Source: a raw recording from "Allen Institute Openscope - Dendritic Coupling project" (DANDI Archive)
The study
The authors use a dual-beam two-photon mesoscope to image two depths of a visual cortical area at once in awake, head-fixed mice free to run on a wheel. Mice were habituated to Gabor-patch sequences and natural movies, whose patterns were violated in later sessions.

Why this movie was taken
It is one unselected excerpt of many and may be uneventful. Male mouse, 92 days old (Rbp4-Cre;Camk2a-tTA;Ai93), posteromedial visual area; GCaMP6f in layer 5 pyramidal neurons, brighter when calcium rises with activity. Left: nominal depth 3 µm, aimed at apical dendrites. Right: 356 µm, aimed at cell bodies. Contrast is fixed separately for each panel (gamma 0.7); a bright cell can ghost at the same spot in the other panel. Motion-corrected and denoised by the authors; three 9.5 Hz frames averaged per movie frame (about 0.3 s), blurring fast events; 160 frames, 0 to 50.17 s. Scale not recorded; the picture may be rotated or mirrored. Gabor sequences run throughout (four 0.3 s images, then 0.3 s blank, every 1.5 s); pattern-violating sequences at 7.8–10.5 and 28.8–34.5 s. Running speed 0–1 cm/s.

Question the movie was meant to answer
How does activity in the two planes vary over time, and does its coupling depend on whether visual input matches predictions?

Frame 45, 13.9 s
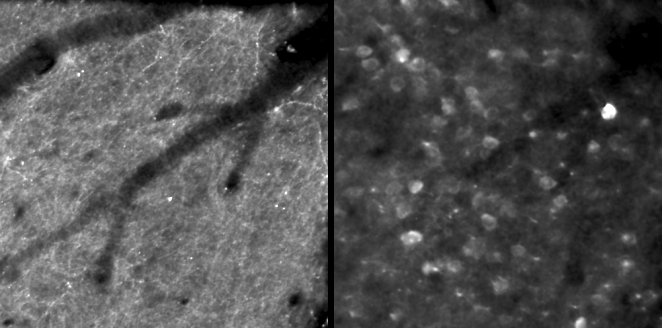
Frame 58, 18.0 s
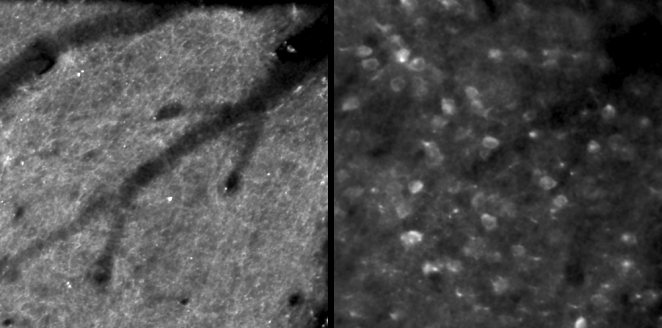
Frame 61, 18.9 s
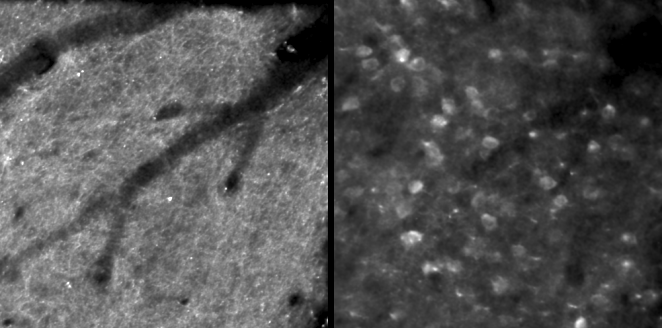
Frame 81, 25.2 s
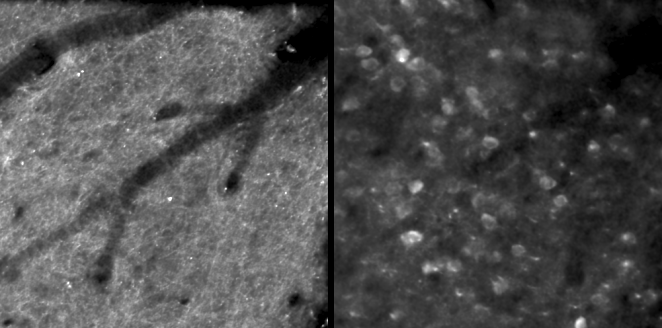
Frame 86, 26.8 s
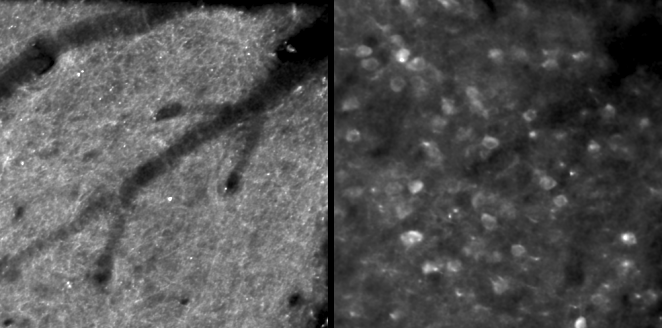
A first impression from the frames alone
A tuft burst occurs in the first expected Gabor sequence after each of the two violating blocks. Frames show: tuft branches light at 11.0-11.4 s and, more widely, at 35.3-35.7 s. From the stated timing (four 0.3 s images, 0.3 s blank, blocks ending at 10.5 and 34.5 s), expected sequences should restart near 10.8 and 34.8 s, so both events fall about 0.2-0.9 s into the first returning sequence. Different branches respond each time. Inference: the return of the learned pattern, or release from lower activity during violation, may drive tufts, rather than the violation itself. The notes mention this timing only for the second block. Two cases cannot exclude chance, since similar bursts occur far from any transition.

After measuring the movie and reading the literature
Dendrite flashes after broken patterns look coincidental
Fine dendrites near the brain surface lit up just after both broken-pattern periods in this recording, but they also lit up in 10 of 25 other normal sequences, and in three other recordings only one of six such returns to the normal pattern showed a flash, so coincidence is the likeliest explanation.

Layer 5 pyramidal neurons send a tuft of fine branches to the cortical surface, where predictive inputs are thought to arrive. The first reader saw tuft branches light up in the first regular Gabor sequence after both violating blocks and suggested that the returning pattern, or release from a quiet period, drove them. The decisive test, aligning every block of the session, could not be run; only eight transitions in four clips were available.

The events are real, in 2 of 2 first-returning sequences. At 11.0-11.4 s branches at the right edge brighten; at 35.3-35.7 s a larger set brightens, including a winding branch below the diving vessel. They are thin, brief and branch-shaped, on an unmoved vessel pattern. The two sets share only 19 px, so largely different branches responded.

The link to the transition is weak. Events also occur in 10 of 25 other regular sequences, several larger, at 2.2, 13.6 and 27.8 s. About 10% of random sequence pairs do as well (5-17% across settings), with no allowance for the pattern having been noticed after the fact.

It did not repeat. In the three other clips with violations 1 of 6 first-returning sequences held an event. The same mouse eight days earlier showed vivid tuft events, some within a violating block, but none after either block. Pooled, the count is 3 of 8 against 25 of 97 (p 0.36), and the mean rank is 0.49, where chance is 0.5. Two results lean the other way: counting only large events gives 3 of 8 against 16 of 97 (p 0.16), and under one timing convention violating sequences hold fewer events (2 of 22 against 27 of 97, p 0.05), though not under the other (p 0.33). One comparison clip has a dim tuft plane and adds little.

Timing also argues against the returning pattern. In the sister study, violating sequences share their first three images with regular ones. If that holds here, which is inferred because the record does not say, the mouse could not know the pattern had returned until about 11.7 and 35.7 s. The rises are visible in frames at 11.04 and 35.34 s. The first margin is clear; the second is within the blur of frame averaging and denoising. Release from a lull needs no such knowledge, but lulls of ten seconds also occur within regular stretches.

The best reading is sparse, multi-branch tuft events that coincided with two transitions. Their cause is untested. Widespread tuft events are already described in V1 layer 5 neurons (PMC6974354). An after-effect of violation would be new, but is not shown.

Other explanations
1. Return of the learned pattern drives tufts (about 2%). For: timing in 2 of 2 blocks here. Against: onset before the fourth image if the design is A-B-C-U; 1 of 6 in other movies. Caveat: design not stated in the record, and the second margin is within averaging and denoising blur.
2. After-effect of the violating block, such as rebound or release from lower activity (about 6%). For: needs no pattern recognition; 0 of 6 violating sequences here hold an event over 8 per thousand; borderline pooled deficit under one timing convention. Against: lulls of about 10 s within regular stretches (13.6-24.3, 36.9-47.3 s); 3 of 6 violating sequences in rec_15985138 hold events and are followed by none.
3. Response to the particular image content of those sequences (about 3%). Untested: orientations not given.
4. Arousal, whisking or pupil change. Untested; it may set event timing without any link to violation, so it is compatible with coincidence. For: mean brightness of both planes fluctuates together. Running is 0.
5. Movement, excerpting, averaging or crosstalk producing the tuft signal (under 1%). Branch-shaped, vessels fixed. Excerpting does limit the sample to two transitions.

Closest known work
PMC6974354 (opened, passages; nearest for the events themselves): layer 5 tuft signals in awake V1 are dominated by widespread, highly correlated transients, in darkness and with gratings, still or running. Same: tuft-wide events. Differs: V1, sparse labelling, no pattern violation.
PMC10860604 (opened, passages; nearest for the stimulus): sister study; blocks end in A-B-C-U-G sequences and responses to violating images evolve over days. Differs: responses to the violation, not to its end.
PMC10192216 (opened, passages): data paper; only the fourth image is replaced, with new locations and orientation shifted 90 degrees.
PMC10849505 (abstract only): layer 2/3 V1 activity at the expected time of an omitted stimulus.
Left as new: only a possible excess in the first sequence after a block, which is not shown here.

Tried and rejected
Rank test at four z thresholds (4, 5, 7, 10) and two windows: no pooled excess (p 0.35-0.54). Event counts at three sizes (5, 8, 12 per thousand) and two timing conventions: first-returning excess p 0.16-0.69; violating-sequence deficit p 0.05-0.66. Global normalisation of each frame against shared brightness swings: events remain. Detector check: it finds the events visible by eye at 1.9, 13.6, 27.8 s here and 16, 31, 34 s in rec_15985138. rec_15985474 has a dim tuft plane with one event over threshold, so its null is weak. Sequences were treated as independent, which neighbouring ones are not. Matching tufts to somata was not possible.

